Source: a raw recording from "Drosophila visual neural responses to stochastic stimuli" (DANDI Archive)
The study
The authors image neurons of the motion-detection circuit in the optic lobe of living fruit flies by two-photon microscopy while the flies view visual stimuli. They alter ion channel expression in single cell types to ask how the timing of excitatory and inhibitory inputs sets the speed tuning of motion detection. Tm3 is one of the excitatory medulla inputs to T4, the direction-selective cells for light edges.

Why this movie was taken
It is one of many recordings, here from a female control fly (Tm3_GC6f, no manipulation listed); others include flies with slowpoke RNAi or NaChBac in Tm3. One panel shows GCaMP6f fluorescence in Tm3 neurons (brighter when calcium rises; 930 nm excitation). The clip is an excerpt of 195 frames, 0 to 59.69 s, about 0.31 s apart, each averaging 4 raw frames (raw frames 5057-5836 of 10105; 13 Hz assumed, although the series header says 3 Hz), so fast changes are blunted. Smoothing is 1 px and contrast is fixed. Scale, orientation and the stimulus shown during the clip are not recorded. Stored frames appear already motion-corrected, so black margins and jumps may occur; bleaching is uncorrected. Horizontal stripes or uniform flicker are probably stray stimulus light. The clip was not chosen for its content and may be uneventful.

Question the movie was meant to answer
Does calcium in unmanipulated Tm3 neurons change over time during a visual-stimulus session, and if so where and with what time course?

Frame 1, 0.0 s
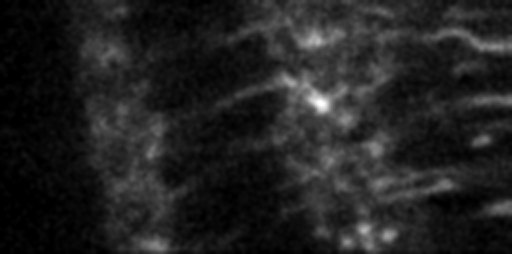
Tm3 neurons carry brightness-increase (ON) signals through the fly's medulla to T4, the first direction-selective cells for light edges. Each Tm3 cell sends a process through the layers, collecting input in outer medulla arbors and releasing transmitter in the deep layers around M9–M10, with a further branch into the lobula. From other work, Tm3 is a major target of L1: light reduces L1's glutamate release, which relieves inhibition, so Tm3 depolarizes and calcium rises. That is not the whole drive, because removing the glutamate-gated channel from single cell types spares ON responses, and GABA-gated channels contribute [PMC6845231]. The study alters ion channels in single cell types to learn how input timing shapes T4. This control recording asks what unmanipulated Tm3 calcium does during stimulation.

Here the Tm3 population shows its layered structure: two bands of tangled arbor, linked by thin, roughly parallel neurites, with thicker neurites running on from the brighter, knobbly band. The bands are probably two medulla layers. Another control fly with the same layout shows rounded bodies beyond the dimmer band; Tm cell bodies lie outside the outer medulla [PMC3088675], so the dimmer band is probably the outer one. The knobs in the brighter band can't be assumed to be output terminals. GCaMP6f signal is modest in most processes, with one branch point or varicosity standing out. That could be raised calcium, or more membrane or indicator there; only change over time will separate these.

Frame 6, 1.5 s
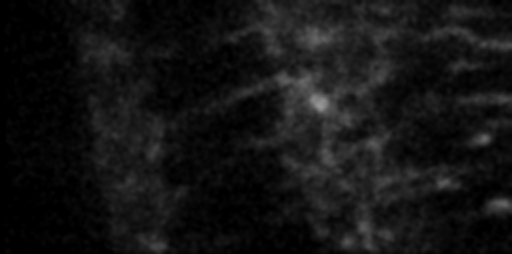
Calcium is probably falling across the Tm3 population. GCaMP6f signal roughly halves in the dimmer arbor layer and drops by about 40% in the brighter band, slowly and unevenly over the first second or so, then sharply in the last 0.3 s. The bright varicosity loses a little less than the compact swellings lower in its band and remains the brightest point there, so its initial brightness probably combined calcium with dense membrane or indicator.

A shared fall could follow a light decrement: L1 would release more glutamate, re-inhibiting Tm3 and closing its calcium channels, while pumps and buffers clear calcium. GCaMP6f takes a few hundred milliseconds to decay, so the final step is about as fast as the sensor could report. A small focus shift could contribute, because most thick neurites beyond the brighter band lose about 40–50% as well, and only one short segment dims little. Lost stray stimulus light is a poor explanation, since the tissue-free edge of the view hardly changes.

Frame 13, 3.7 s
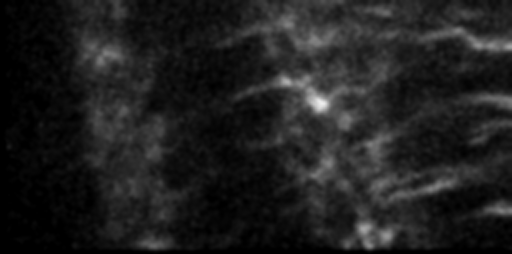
Tm3 signal recovers across both arbor layers, probably in part because calcium re-enters after the earlier fall. It stays low for about 1.5 s first: a small rise by 2.2 s gives way to a dip at 2.5 s, and the real climb comes between 3.1 and 3.7 s. The dimmer layer's arbor ends almost 90% above its 1.5 s level, and the bright varicosity and the compact swellings lower in its band also end brighter. A low state this long outlasts GCaMP6f decay, so drive was probably weak and then returned. If so, this would fit a light increment reducing L1's inhibition of Tm3, but no stimulus record can confirm that.

Tissue movement through the focal plane is also likely. The linking neurite beside the varicosity brightens near the band while its far stretch fades, and beyond the band, small bright spots give way to longer stretches of neurite. Calcium alone would not redraw those paths. The broad rise in the arbors is better evidence for calcium than the sharpened neurites.

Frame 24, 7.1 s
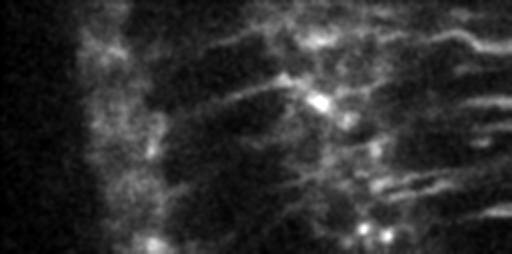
Tm3 calcium probably rises strongly here, and the dimmer layer's arbor nearly doubles its signal between 3.7 and 7.1 s. Most of the gain comes in two steps, one by 4.3–4.9 s and another between 6.5 and 7.1 s, separated by a plateau that sags slightly. In the last step the bright varicosity, a smaller swelling beside it, a neighbouring arbor patch and the diffuse arbor of the other layer brighten together, as expected if depolarization spreads through the cells, perhaps after a light increment relieves L1's inhibition. The stimulus is unknown.

The thick neurites beyond the band gain by about as much as the arbors in that step, so it could be calcium rising throughout the cells or better focus, and it doesn't localize calcium entry. Slow tissue drift is also present. The linking neurite can now be followed almost to the other layer, the lower swellings resolve into two compact spots, and a knot between them and the varicosity fades after 4.9 s. The varicosity's persistence through these shifts supports its being a dense, indicator-rich structure, not simply a site of transient calcium.

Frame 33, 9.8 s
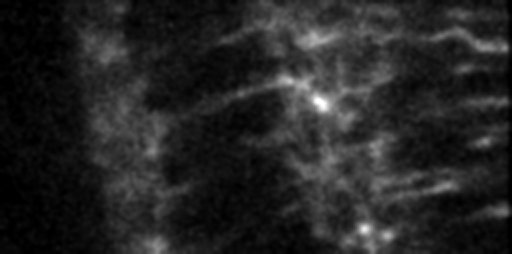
Tm3 calcium probably falls back here, undoing much of the rise that ended at 7.1 s. The arbors hold most of their signal to 8.3 s, about 5 s after the rise began, then decline steadily: the dimmer layer's arbor is down about 17% from 8.0 to 8.6 s and about a third by 9.8 s. The bright varicosity and the compact swellings lower in its band dim with it. At 8.6 s two of the thick neurites beyond the band have kept their brightness while two others have dimmed at least as much as the arbors, so the selectivity for arbors is only partial. The loss over 1.5 s is slower than GCaMP6f decay alone, which suggests that drive is fading as well as calcium being cleared. Renewed L1 inhibition could cause it, but the stimulus is unknown.

The last change looks partly like tissue movement. By 9.8 s one of the paired neurites and the swelling at its end fade, and a thick neurite beyond the band weakens while a short segment near it brightens. The linking neurite stays clear, so these opposing changes shouldn't be read as local calcium signals.

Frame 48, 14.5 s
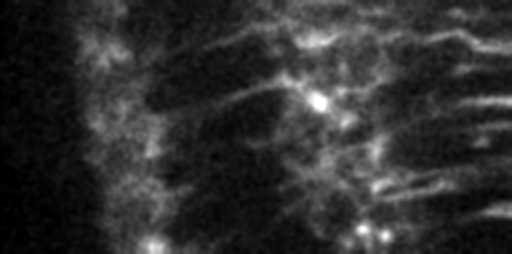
Tm3 calcium probably falls further, stays low, then rises well above its 9.8 s level. Between 9.8 and 11.4 s the bright varicosity, its neighbouring arbor and the other layer dim together, while several thick neurites beyond the band hold fairly steady and one even brightens. That selective loss fits less calcium entry into arbors and varicosities. The whole decline since 8.3 s has taken nearly 3 s, slower than GCaMP6f decay alone, suggesting drive that fades or stays weak, perhaps through renewed inhibition from L1.

Recovery is small and patchy through 12.9 s, begins clearly at about 13.2 s and by 14.5 s has more than doubled the other layer's signal, with the varicosity, compact swellings and brighter band rising together. It starts about 10 s after the previous rise began near 3.1 s. Depolarization spreading through each Tm3 cell could raise calcium in both layers at once, as a light increment might do, but the stimulus is unknown.

Thick neurites also brighten late, and the paired neurites and nearby swellings sharpen from 13.5 s, so tissue movement probably adds to this rise. The earlier fall is therefore the cleaner evidence that arbors and neurites differ.

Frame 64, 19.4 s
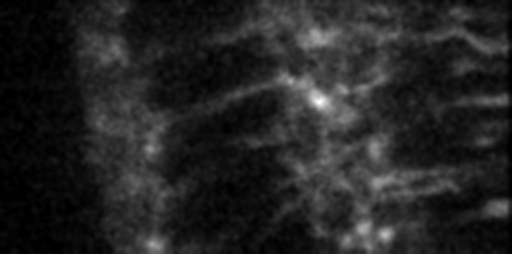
Tm3 calcium probably stays raised for about 4 s, then falls. From 14.5 to 18.2 s the bright varicosity, compact swellings and both arbor layers keep their signal. In other work Tm3 responds transiently to a light step [PMC6845231], so one brief response wouldn't explain this plateau. Repeated ON drive blurred by GCaMP6f decay could, such as flicker or moving edges. One knot below the varicosity brightens by 17.8 s while its neighbours change less, which could be a local calcium rise or a shift into focus.

Between 18.5 and 19.4 s the varicosity, that knot and both arbors dim together. The thick neurites beyond the band dim by a similar fraction and one looks broader and blurred, while the linking neurite's far stretch becomes clearer, so a focal shift probably contributes. The timing nevertheless favours a real calcium fall: it starts about 10 s after the fall that began at 8.3 s, just as the second rise began about 10 s after the first, and again ends a high state of about 5 s. Two passes through the same sequence at the same interval suggest a repeating drive, probably the stimulus, though no stimulus record is available.

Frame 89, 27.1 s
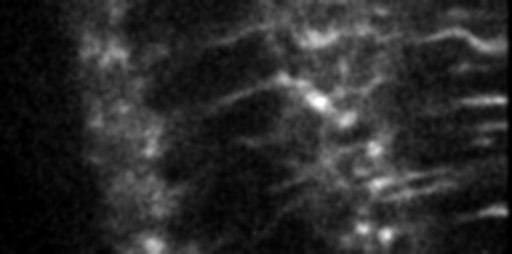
Tm3 calcium probably stays low for several seconds, then rises again. From 19.4 to 21.8 s the bright varicosity and both arbor layers dim by about a quarter to a third while most thick neurites beyond the band keep their signal, so reduced calcium entry into arbors and varicosities is convincing here. Signal recovers partly by 23.4 s, about 10 s after the second rise began, then stalls and sags in places at 24.6 s. By 25.8 s the varicosity and the other layer brighten clearly without a matching gain in the thick neurites, which fits renewed depolarization, perhaps as light relieves L1's inhibition, though the stimulus is unknown. This third rise keeps roughly to the 10 s interval but is weaker and about 1.5 s slower to reach half height than the second.

The further gain by 27.1 s is mixed: compact swellings, paired neurites and thick neurites all sharpen, so tissue probably moves into better focus. The knot below the varicosity lags it at 25.8 s and then jumps at 26.2 s. If this is the knot that brightened by 17.8 s, focus probably explains much of that change too.

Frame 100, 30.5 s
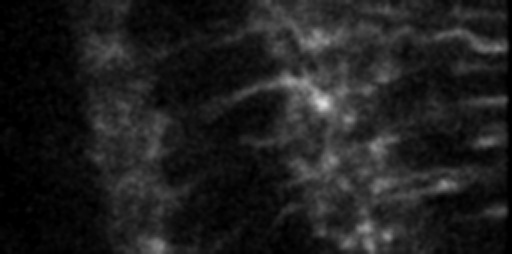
Tm3 calcium probably stays raised until 28.3 s, then falls. By 28.9 s the bright varicosity and the diffuse arbor of the other layer have dimmed clearly and the compact swellings somewhat, and the loss deepens through 29.8 s. At 28.9 s most straight thick neurites beyond the band are still unchanged, although the curved one has dimmed, so reduced calcium entry into arbors and varicosities is the better reading. By 29.8 s the thick neurites have lost some signal as well, but mostly less than the other layer. The fall begins about 10 s after the last one, at 18.5 s, the third repeat of this timing. The first step is fast enough to approach GCaMP6f decay, and the slower tail suggests that drive stays weak, perhaps because L1 again inhibits Tm3. A repeating stimulus is the likeliest cause, though it is not recorded.

The last step, to 30.5 s, is mainly a tissue shift. Several thick neurites fade, yet the linking neurite brightens beside the varicosity, a swelling appears along the paired neurites, and the compact swellings give way to a looser cluster of spots. A calcium fall may continue underneath, but these opposing changes can't show it.

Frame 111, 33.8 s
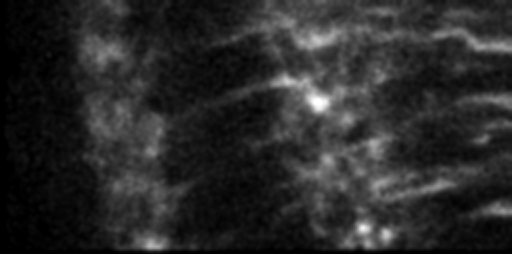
Tm3 calcium probably falls further, stays low for about 1.5 s, then rises steeply. By 31.7 s the arbor around the bright varicosity and the diffuse arbor of the other layer dim by roughly a quarter while most thick neurites beyond the band keep their signal, fitting weaker calcium entry into arbors and varicosities. The low state lasts through 33.2 s, longer than GCaMP6f decay alone would explain, so drive probably stays weak.

By 33.8 s both arbor layers, the varicosity and the compact swellings brighten together within about 0.6 s, and the other layer doubles its signal. This fourth rise starts about 10 s after the third began, so the cycle continues. Such a fast, shared rise fits depolarization spreading through the Tm3 cells, perhaps as light relieves L1's inhibition, though the stimulus is not recorded. Focus probably contributes: the thick and paired neurites brighten strongly too, while a thin neurite leaving the varicosity, distinct at 33.2 s, becomes hard to follow. The diffuse arbor of the other layer, which gains as much as almost any structure, and the timing are the better calcium evidence.

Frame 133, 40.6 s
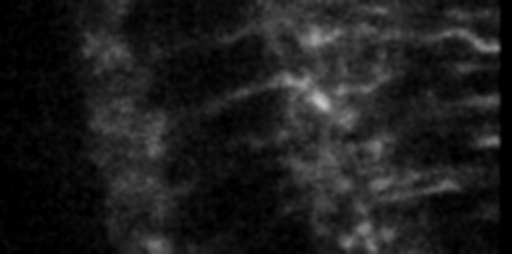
Tm3 calcium probably stays raised, wavering, until about 38.5 s, then falls. Both layers keep climbing to 34.8 s, dip by about a quarter at 35.1 s and are weakest at 36.0 s, yet even then the other layer's arbor is nearly double its previous trough. By 37.2 s both arbor layers and the varicosity brighten again, and after another short dip the signal is high at 38.2 s. These are fluctuations within one high state. Some could be successive bursts of ON drive within it, but the dips also reach the linking and thick neurites, so small focal shifts probably contribute.

From 38.5 to 39.4 s both layers lose about a quarter to a third of their signal, and they are lower still at 40.6 s. A shift large enough to expose a blank margin precedes this, the varicosity stretches toward its neighbouring swelling, and thick neurites change in opposite directions, so focus contributes. The fall nevertheless starts about 10 s after the one at 28.3 s and again ends roughly 5 s of raised signal, which makes a real loss of calcium likely. Returning L1 inhibition could cause it, though the stimulus is not recorded.

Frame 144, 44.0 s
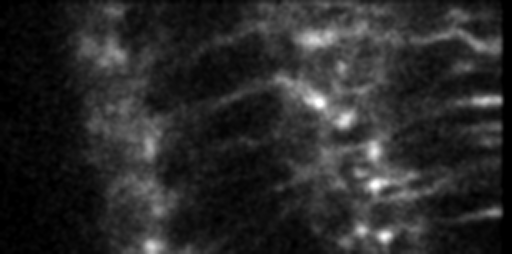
Tm3 calcium probably stays low until 42.8 s, then rises strongly across the population. Until 42.5 s the tissue moves back and forth through focus: a thick neurite beyond the band appears, fades and returns, and the knots below the varicosity sharpen and blur. By 42.8 s the tissue has largely settled, yet both arbor layers are still dim, so the previous fall probably wasn't only a focal change.

From 42.8 to 44.0 s the bright varicosity, its neighbouring swelling, the knots below and the compact swellings brighten by about 55–90%, and the other layer's arbor doubles. The straight thick neurites beyond the band gain less, although the curved and paired ones brighten strongly. With so little sideways movement, this is among the clearest evidence here for calcium rising in arbors and varicosities. It begins about 10 s after the steep rise at 33.2 s, the fifth on this schedule, as a repeating stimulus would produce. The rise continues for over a second, suggesting sustained or repeated depolarization. Light relieving L1's inhibition could drive it, but the stimulus is not recorded.

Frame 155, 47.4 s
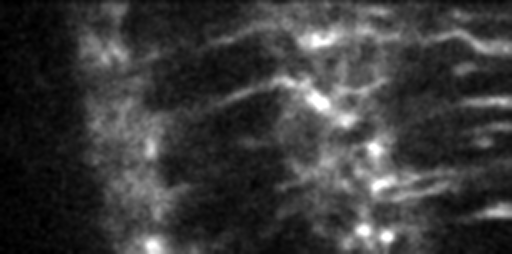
Tm3 calcium probably stays raised and keeps climbing. Both arbor layers gain further from 44.0 to 44.9 s, dip briefly at 45.5 s without falling below their 44.0 s level, and recover by 45.8 s. The tissue slides enough for the blank margin to close by about 46.2 s, so focus may account for some of these small changes. The knot just below the bright varicosity fades at 45.5 s while the varicosity stays strong and the linking neurite sharpens. Neighbouring parts differing this way suggest movement more than local calcium signals.

Between 46.8 and 47.4 s the compact swellings, the swelling beside the varicosity and both arbor layers brighten together by about a quarter or more, reaching the highest signal so far. The paired, linking and thick neurites gain as well, so better focus probably adds to the step. Still, a high state that grows over 4 s is the opposite of a brief response that decays. Repeated ON drive, each increment relieving L1's inhibition before GCaMP6f has decayed, could build such a ramp, though the stimulus is not recorded.

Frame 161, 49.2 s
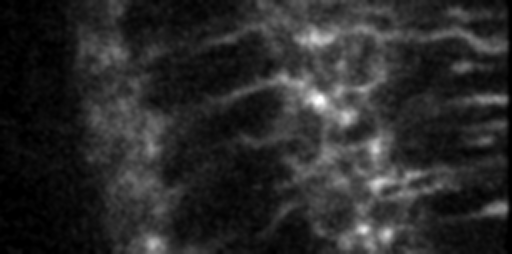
Tm3 calcium probably declines again, ending the raised state that peaked at 47.4 s. The loss is gradual through 48.6 s, with the other layer's diffuse arbor weakening by almost a fifth while the bright varicosity and the knot below it largely hold; the varicosity is bright enough to clip the display, so its early loss may be hidden. Then, within about 0.6 s, the varicosity, its neighbouring swelling, that knot, the compact swellings and both arbor layers dim together. This last step is about as fast as GCaMP6f can decay, so calcium channels in many Tm3 cells may be closing at once, perhaps as L1 inhibition returns, though the stimulus is not recorded. It comes about 10 s after the fall at 38.5–39.4 s, in step with the earlier cycles.

Tissue movement contributes too. A hooked neurite between the layers and a curved one below it come into view from 47.7 s, as a blank margin later opens. The thick neurites beyond the band dim about as much as the arbors in the fast step, so it can't separate calcium from focus by itself. The repeated timing is the stronger evidence for a calcium fall.

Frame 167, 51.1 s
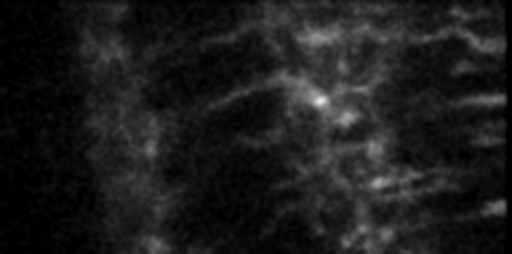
Tm3 calcium probably keeps falling, extending the decline that began after 47.4 s. The diffuse arbors of both layers and the compact swellings lose signal in gradual, uneven steps, and by 51.1 s they are down by about a third to nearly a half from 49.2 s. This lasts longer than GCaMP6f decay alone would after the channels close, so calcium entry probably tapers off or stays weak. Returning L1 inhibition could do this, though the stimulus is not recorded.

Focus wavers partway through: at 49.8–50.2 s several thick neurites beyond the band fade, while the bright varicosity holds or brightens and the linking neurite sharpens. Those opposing changes aren't local calcium signals. From 50.5 s the thick neurites and the knots below the varicosity keep much the same shapes as at 49.2 s, suggesting a similar plane, so the arbor loss is probably real. The thick neurites are also dimmer by roughly 15–40%, so the loss isn't confined to arbors; calcium may be falling throughout the cells, with the varicosity and straight neurites changing least.

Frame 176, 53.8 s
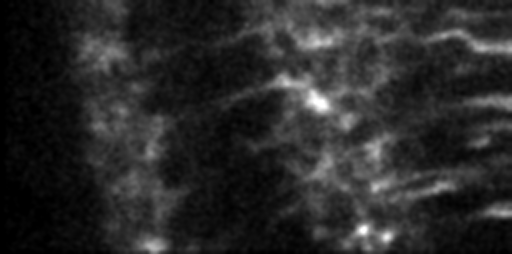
Tm3 calcium probably reaches another trough, then rises steeply across the population. The decline continues to 51.7 s, and by 52.9 s the bright varicosity, the knot below it, the compact swellings and both arbor layers are all dim. Most thick neurites beyond the band stay visible, which fits weak calcium entry into arbors and varicosities better than general dimming. Lasting over a second, the low state outlives simple GCaMP6f decay, so drive probably stays weak.

Between 53.2 and 53.8 s the varicosity, compact swellings and both arbor layers brighten together, most ending above their 51.1 s level, and the other layer doubles its signal. This is the sixth rise, again about 10 s after the one before. Depolarization spreading through the Tm3 cells could do this, perhaps as light relieves L1's inhibition, though the stimulus is not recorded. Focus adds to it: the paired and thick neurites also brighten by about half or more, while the linking neurite's far stretch stays faint. The other layer's diffuse arbor and the repeated timing are again the better calcium evidence.

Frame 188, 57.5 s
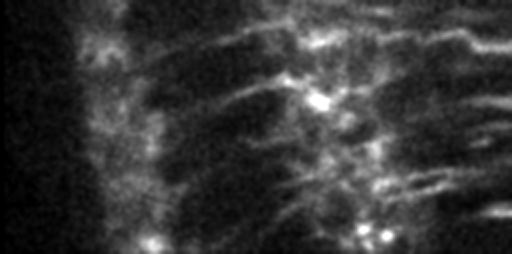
Tm3 calcium probably keeps building after the 53.8 s rise. Both arbor layers climb almost steadily, with only small dips in places, and by 57.5 s the other layer's diffuse arbor is about 40% and the brighter band about a third above their 53.8 s levels. The compact swellings stay level until 56.3 s, then gain as well. The bright varicosity appears to gain less, but it is bright enough to clip the display. Over the same time the straight thick neurites beyond the band change little, so focus explains the arbor gain poorly and rising calcium in both layers explains it well. A signal that grows for almost 4 s outlasts GCaMP6f decay and isn't the decaying response reported for Tm3 after a light step [PMC6845231]. Depolarization is probably sustained or repeated, perhaps by light increments relieving L1's inhibition, though the stimulus is not recorded.

Tissue movement reshapes some of the rest. The linking neurites become traceable far toward the other layer from 55.1 s, and the compact swellings loosen into a cluster before separating again at 57.5 s. The paired neurites sharpen late.

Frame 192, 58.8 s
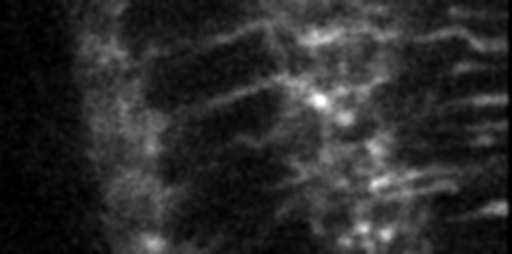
Tm3 calcium probably falls, ending the raised state that followed 53.8 s. Both arbor layers first rise a little further, to their peak at 57.8–58.2 s. Then, over about 0.6 s, the bright varicosity, its neighbouring swelling, the knot below, the compact swellings and the other layer's diffuse arbor dim together by about 15–30%, mostly in the last step. That is about as fast as GCaMP6f can decay, so calcium channels in many Tm3 cells may be closing at once, perhaps because L1 inhibition returns. The high state has again lasted about 5 s, and the fall comes about 10 s after the last, as expected if a repeating stimulus drives it. The stimulus itself is not recorded.

The tissue also moves: a blank margin opens from 58.5 s and short neurite segments beyond the band come into view. The curved thick neurite dims more than the arbors and the paired neurites weaken, so focus probably contributes. Several other thick neurites lose less than the arbors, however, and the linking neurites stay traceable. This is moderate evidence for a real calcium fall from the brightness alone, and stronger when the timing is included.

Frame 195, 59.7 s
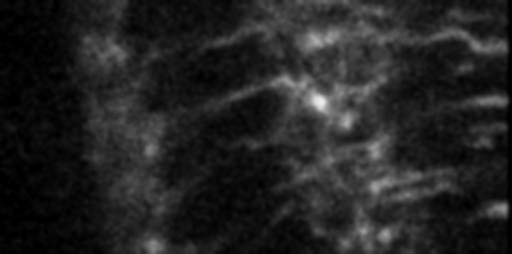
Tm3 calcium probably continues the fall seen at 58.8 s, and the clip ends partway down, with the arbors still well above the level of earlier troughs. Focus softens at 59.1 s: the bright varicosity smears toward its neighbouring swelling, and the paired neurites and some thick neurites blur. By 59.7 s several thick neurites beyond the band are again about as clear as at 58.8 s, yet the compact swellings and both diffuse arbors are dimmer, by a fifth to more than a quarter. That comparison favours a real loss of calcium in arbors and varicosities, perhaps under renewed L1 inhibition. A thin neurite emerging beside one swelling shows the plane isn't identical.

Across the clip, unmanipulated Tm3 calcium very probably changes in a regular cycle: about 5 s high and 5 s low, six times over, with both layers moving together within one frame. Rises take about 0.6–2 s and falls about 3 s. Other recordings in this dataset, from this fly and from others, show the same period of about 10 s, so a repeating visual stimulus is the likeliest cause. Without the stimulus record, the cycle can't be assigned to light increments or to any particular pattern.

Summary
Tm3 neurons relay brightness increases (ON signals) to T4. From other work, light reduces L1's glutamate release, relieving inhibition of Tm3, with GABAergic and indirect inputs also contributing [PMC6845231]; depolarization then raises calcium, and GCaMP6f brightens. Here two arbor layers, probably medulla layers, are joined by thin neurites, with thicker neurites beyond the brighter layer. Which layer is input and which output was not recorded; the dimmer one is probably the outer one.

Tm3 calcium very probably rose and fell in a regular cycle of about 10 s, with both layers changing together. After a low state at about 1.5–3 s, rises began near 3, 13, 23, 33, 43 and 53 s, and falls near 8, 18, 28, 38, 48 and 58 s. Each high state lasted roughly 4–6 s and roughly doubled the dimmer layer's signal. The third cycle was the weakest and slowest to rise; the fifth and sixth kept climbing to peaks near 47.4 and 58 s. The clip ends partway through the sixth fall. Tissue movement altered the size of many changes but does not explain their timing.

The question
Yes. Unmanipulated Tm3 calcium very probably changes, throughout both arbor layers and their varicosities and, to a lesser extent, in many neurites. The time course is about 5 s high and 5 s low, with rises of about 0.6–2 s and falls of about 3 s. The rise from 42.8 to 44.0 s and the climb from 53.8 to 57.5 s are the clearest single events, because the arbors gained much more than the straight thick neurites. Falls near 18.5 and 38.5 s coincide with focus shifts but keep the same schedule. Stray stimulus light is not the source, since the tissue-free edge hardly changes. Other recordings in this dataset, from the same fly, two other control flies and two flies with altered Tm3 channels, also cycle at about 10 s, so a repeating stimulus is the likeliest cause. The stimulus record is still needed to say which phase was which, and averaging blunts faster kinetics.

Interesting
1. Both layers brighten and dim together, within one 0.3 s frame. Depolarization may spread through whole Tm3 cells, or many cells may share input. Confidence in the synchrony is high, in the cause low. Sparse labelling with a calcium-insensitive red marker would allow both arbors of one cell to be compared, and faster imaging could reveal a delay.

2. A few straight thick neurites change by about 30–40% over the cycle, while the brighter band changes by about 70% and the dimmer layer more than doubles. The curved, paired and linking neurites change nearly as much as the brighter band. Calcium channels may be concentrated at arbors, or thick neurites may dilute calcium entering across their membrane. Focus and differing background also affect these ratios. Confidence is moderate for the difference, low for the cause. Voltage imaging alongside calcium imaging, plus tagging of endogenous channels, could separate these.

3. High states last about 5 s and sometimes keep climbing, although Tm3's response to a 5 s light flash is reported to be transient [PMC6845231]. Repeated increments within each high phase, such as flicker or moving edges, could sustain the signal through GCaMP6f decay; slow calcium clearance could also build it up. Confidence is high for the pattern, low for the cause. Aligning calcium to the stimulus record, and comparing a steady light step with flicker of the same duration, would test this.

